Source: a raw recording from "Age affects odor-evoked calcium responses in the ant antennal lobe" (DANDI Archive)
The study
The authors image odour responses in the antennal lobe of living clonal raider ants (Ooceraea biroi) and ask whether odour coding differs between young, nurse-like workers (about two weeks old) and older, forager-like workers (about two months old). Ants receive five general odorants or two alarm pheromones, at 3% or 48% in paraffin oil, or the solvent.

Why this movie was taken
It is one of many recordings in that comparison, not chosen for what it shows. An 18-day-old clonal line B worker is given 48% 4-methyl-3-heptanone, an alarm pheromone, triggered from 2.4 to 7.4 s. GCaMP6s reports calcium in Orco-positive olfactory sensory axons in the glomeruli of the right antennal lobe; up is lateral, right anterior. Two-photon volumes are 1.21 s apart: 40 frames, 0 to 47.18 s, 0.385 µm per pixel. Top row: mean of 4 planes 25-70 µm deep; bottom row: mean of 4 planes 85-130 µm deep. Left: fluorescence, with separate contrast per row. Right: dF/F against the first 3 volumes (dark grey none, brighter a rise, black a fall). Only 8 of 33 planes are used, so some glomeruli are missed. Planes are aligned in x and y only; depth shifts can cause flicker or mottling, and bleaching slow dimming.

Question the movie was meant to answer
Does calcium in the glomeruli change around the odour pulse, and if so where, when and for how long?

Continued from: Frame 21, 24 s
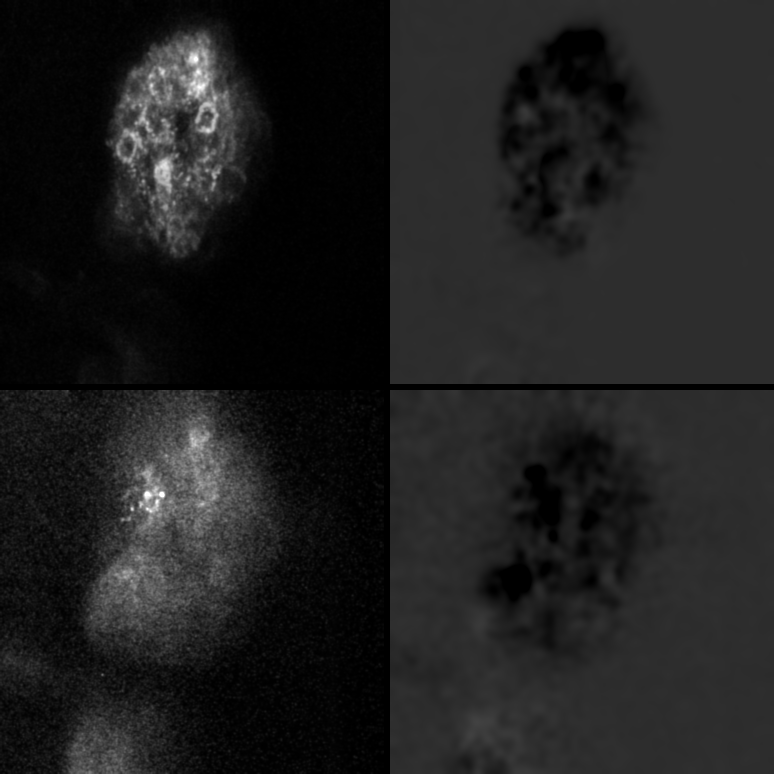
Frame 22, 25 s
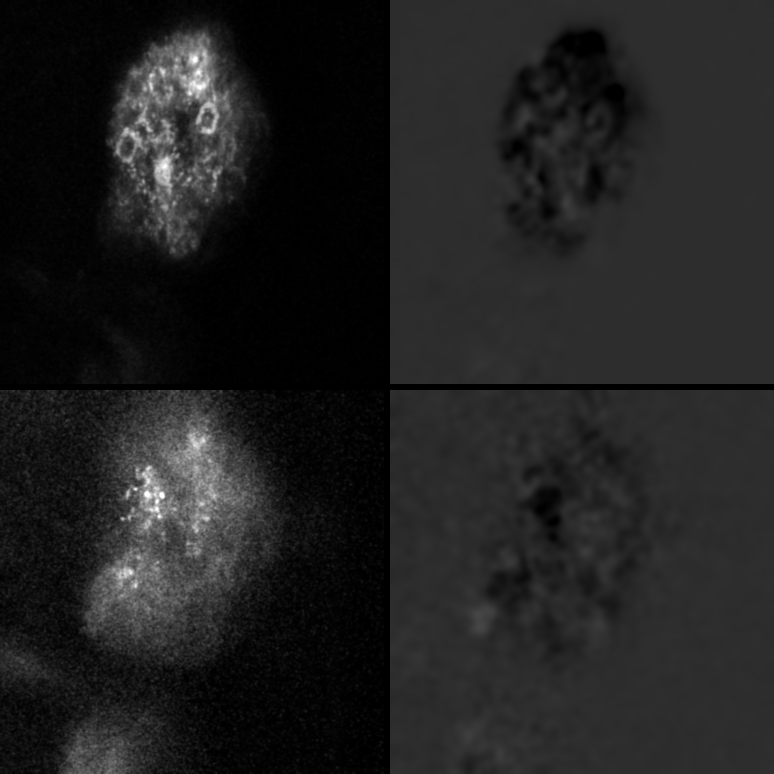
The antennal lobe is moving back from its third jolt, and its deep axons return to the imaged planes within a single volume. Puncta reappear anterior to the main cluster, that cluster regains its lateral puncta, and the posterior string condenses out of haze. The steep dF/F falls shrink together with this restored anatomy, so they reflected displacement rather than inhibition of resting firing.

The posterior-medial patch is again about 45% above baseline, beside the still-dim string, about 18 s after the pulse. It has dimmed and recovered with all three jolts, but so has the tissue around it, and after each return it stands well above where it was before 7 s. Movement alone would bring it back to its resting level with the anatomy, so lingering pheromone-evoked calcium remains the better explanation.

The shallow mosaic recovers less completely: terminals begin to refill near the centre and the faint anterior-medial ring fades, but the lateral and anterior terminals stay well below baseline. A similar lag at 21 s was largely reversed one volume later, so incomplete return is probable, with bleaching adding to it.

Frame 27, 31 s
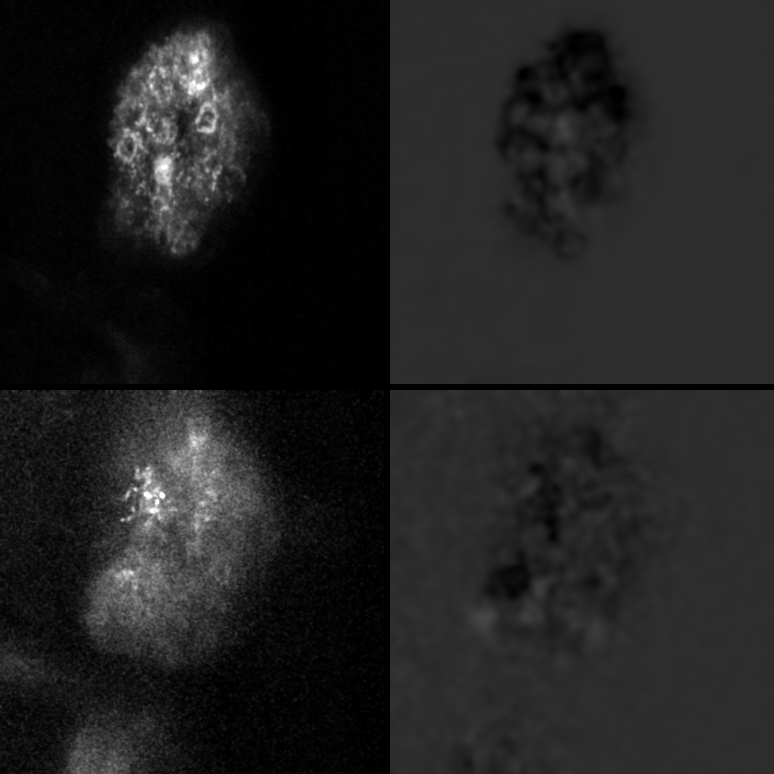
The posterior-medial glomerulus begins a slow decline, about 20-24 s after the pulse, as the antennal lobe finishes its return from the third jolt. Its patch stands about 55% above baseline at 27-28 s and about 40% by 30-31 s, while the adjacent haze returns to near its resting level. A gradual fall over tens of seconds is what calcium would do as odour clears and firing subsides; responders in other ants given this pulse also decay slowly, though at different rates. The neighbouring posterior string dims at the same time, so drift may contribute.

The hollow ring near the centre of the shallow mosaic re-forms and stays intact, and many shallow falls ease. No fourth jolt is visible through 31 s. One repeating every 5-6 s was due near 29-30 s, so its absence weakens the idea of regular contraction or pumping.

From 28 to 31 s, the deep posterior string narrows to a few terminals as its dF/F fall deepens, while puncta in the main cluster keep their arrangement. The lateral and anterior shallow terminals dim again by 31 s. Slow focal drift plus bleaching probably explains this; reduced resting firing cannot be excluded.

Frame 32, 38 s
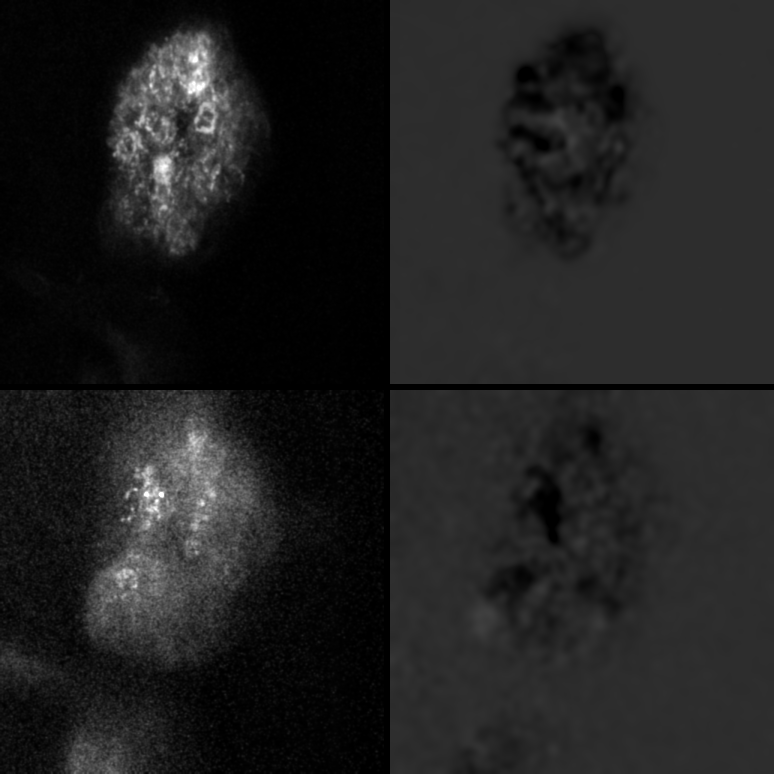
The antennal lobe makes small depth excursions on top of a slow drift, and the posterior-medial glomerulus continues its slow decline about 30 s after the pulse. Its patch holds near 35-40% above baseline from 33 to 36 s and is about 30% by 38 s, down from about 55% at 27-28 s, fitting gradually falling calcium. No large fourth jolt appears, which further weakens the idea of a regular 5-6 s contraction or pump. The ring of axons at the posterior shallow edge loses its outline at 33-34 s, is crisp again at 35 s and blurs by 38 s, while nearby dF/F bands come and go with it. Firing would not redraw a glomerular rim this way.

The clearest other change is deep: the anterior side of the main cluster falls steadily from about 34 to 38 s. Puncta just anterior to it sharpen, and the posterior string widens into a small cluster as its fall partly eases. These opposing changes favour drift, though bleaching may add to the fall and reduced resting firing cannot be excluded.

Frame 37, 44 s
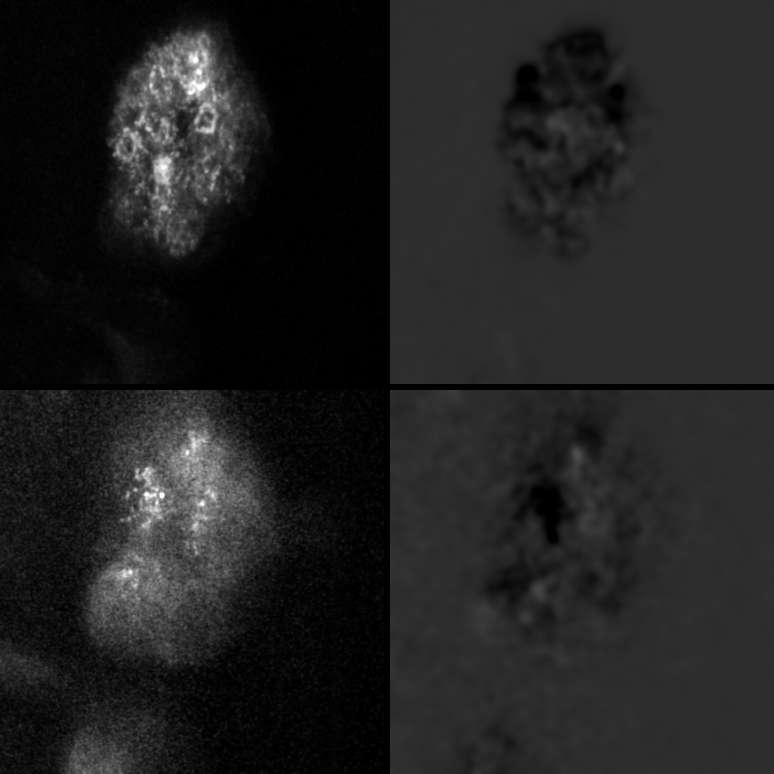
The antennal lobe keeps drifting slightly in depth, with no large fourth jolt, and its posterior-medial glomerulus is now only modestly raised almost 37 s after the pulse. The patch nearly disappears at 39 s, when the surrounding haze also dims, then settles about 20-25% above baseline from 41 to 44 s. The brief loss is probably movement, but the lower level afterwards continues the earlier decline.

The clearest new change is a mild deep rise along the puncta anterior to the main cluster. It builds from about 41 s and by 44 s is strongest in a small patch near the lateral end, immediately beside a fall. As it builds, the posterior group changes from a small ring to a shorter row with a narrow new rise next to it. This paired, regrouped pattern favours a small shift or tilt; bleaching could not produce rises, but spontaneous firing remains possible.

The main cluster's fall extends across its posterior side in a single step between 38 and 39 s, with many puncta preserved. That abruptness favours offset over bleaching; reduced resting firing is untested. In the shallow mosaic, the posterior ring sharpens again while the lateral falls persist.

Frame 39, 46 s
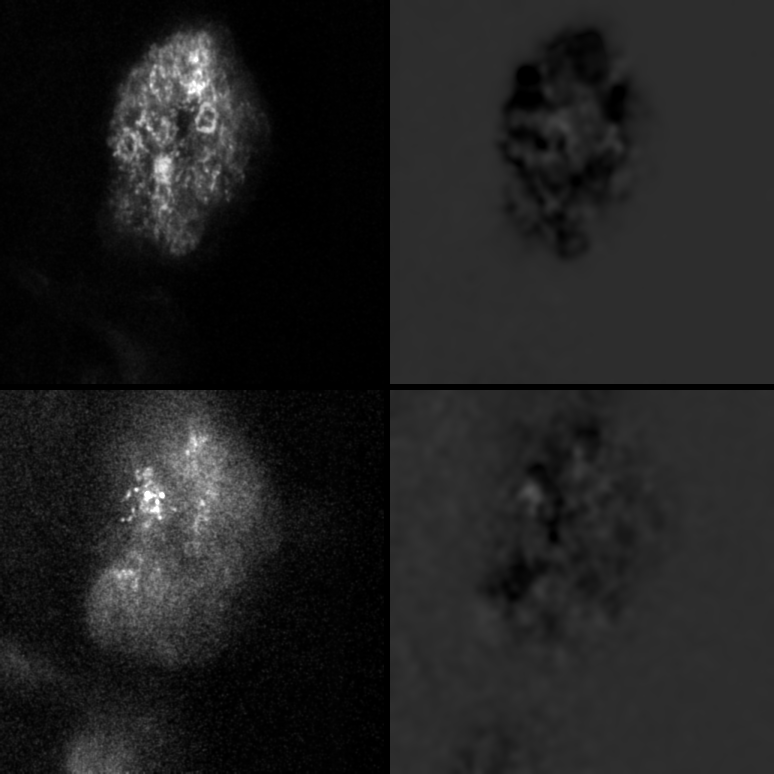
The deep axons shift again through the imaged planes between 45 and 46 s, almost 39 s after the pulse. The main cluster, far below baseline since about 38-39 s, largely recovers within this one volume: its puncta brighten and regroup, a mild rise appears on its posterior side, and only a narrow fall remains along its anterior edge. Meanwhile the puncta anterior to it fade into haze, and the posterior group becomes more diffuse beside a deepening fall. Such opposite, simultaneous changes favour a small shift or tilt, although a spontaneous calcium rise in the main cluster cannot be excluded. So abrupt a recovery also means bleaching contributed little to the cluster's fall.

The posterior-medial patch is faint but still about 20% above baseline, so the probable pheromone response has mostly, not fully, subsided.

The shallow mosaic keeps its central and posterior rings, unlike in the three jolts, but dims further, especially medially, probably from drift and some bleaching.

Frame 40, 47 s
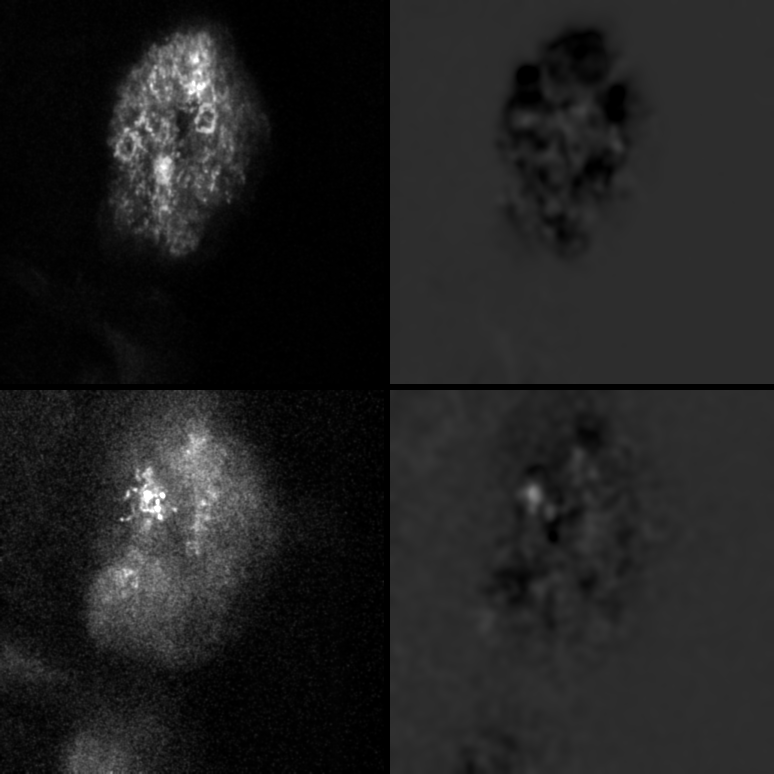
The deep main cluster brightens further as the recording ends, almost 40 s after the alarm pheromone pulse. Its mild posterior-side rise at 46 s becomes compact and clearly stronger, and its puncta regroup into a small ring. Spontaneous calcium entry in one axon group could do this. However, part of the fall along the cluster's anterior edge turns into a slight rise, puncta anterior to it sharpen, and the posterior group rearranges beneath a partly eased fall. A continuing shift or tilt therefore remains the better explanation, and the delay argues against an odour response. The shallow rings persist while lateral terminals dim further, probably through drift and some bleaching.

The posterior-medial glomerulus is now only about 15% above baseline. Across the recording it is the best candidate for a response to 4-methyl-3-heptanone: it rises at 7-11 s, outlasts the nominal pulse by tens of seconds and fades slowly, with movement distorting its course. Other responders could lie in the 25 planes not shown, and movement could hide weak ones.

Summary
Orco-positive sensory axons carry odour-evoked spikes from the antenna into glomeruli, where calcium enters their terminals and brightens GCaMP6s. This movie therefore follows input to the antennal lobe, not projection neuron output. The lobe shifted slightly in depth before the pulse, and no glomerulus rose clearly until about 7 s. From 7 to 11 s a compact deep posterior-medial patch, roughly one glomerulus across, rose to about 70% above its resting fluorescence. The lobe then jolted in depth at about 13, 19 and 24 s, redrawing the axon mosaic and causing steep apparent falls that largely reversed within a few volumes. The patch dimmed with each jolt, as did the tissue around it, but stayed above its surroundings and recovered each time. It stood about 55% above baseline at 27-28 s, then declined to about 15% by the end. This is probably a slow, sparse response to the alarm pheromone. Lateral shallow terminals stayed dim, probably from offset and some bleaching. A compact rise in the deep main cluster at 46-47 s came almost 40 s after the pulse, so movement or spontaneous activity explains it better than odour.

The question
Probably yes, in one place. Calcium appears to rise in one deep posterior-medial glomerulus, beginning at 7-8 s, high from 10 s to nearly 30 s and mostly gone by 47 s. The onset comes about 5 s after the trigger, but glomeruli in two other ants given the same pulse first brighten at the same time, so odour probably reaches the antenna late. Three comparisons favour calcium over displacement. A second recording of this ant with the same pheromone shows a patch in nearly the same place with a similar course; one with ethanol shows none, although deep terminals there dim at least as much. When the shallow anatomy at 15 or 22 s matches that at 4-6 s, the patch is 60-80% above baseline instead of about 10% or less. I am fairly confident, but not certain: the patch lies at a moving tissue edge, and only one ethanol recording of this ant was compared. Fainter rises just anterior to the patch and in deep anterior terminals recur in the second pheromone recording and may also be responses. Weak or sparse responders could be hidden by movement or lie in the 25 unused planes.

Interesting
1. The lobe jolted three times, 5-6 s apart, then stopped. Muscle contraction or haemolymph pumping could move it, perhaps as part of arousal. I am confident of the movement, but not of its cause. A link to the pheromone is doubtful, because the second pheromone recording of this ant has no jolts as large. Filming muscles and body during long pre-odour, solvent and pheromone trials would test this.

2. Some shallow glomeruli are hollow rings (clear at 22 s), while others are filled. Sensory axons may occupy the rim around a core of other neurites. The rings are clear, their composition is a guess, and optical sectioning could contribute. Co-labelling sensory axons, projection neurons and synapses in three dimensions would test it.

3. The posterior-medial patch stays raised for tens of seconds after a 5 s pulse. Lingering odour at the antenna, prolonged firing or slow calcium clearance could each cause this, and the movie cannot separate them. Measuring odour concentration at the antenna and recording spikes alongside fast imaging with a calcium-insensitive second fluorophore would do so.

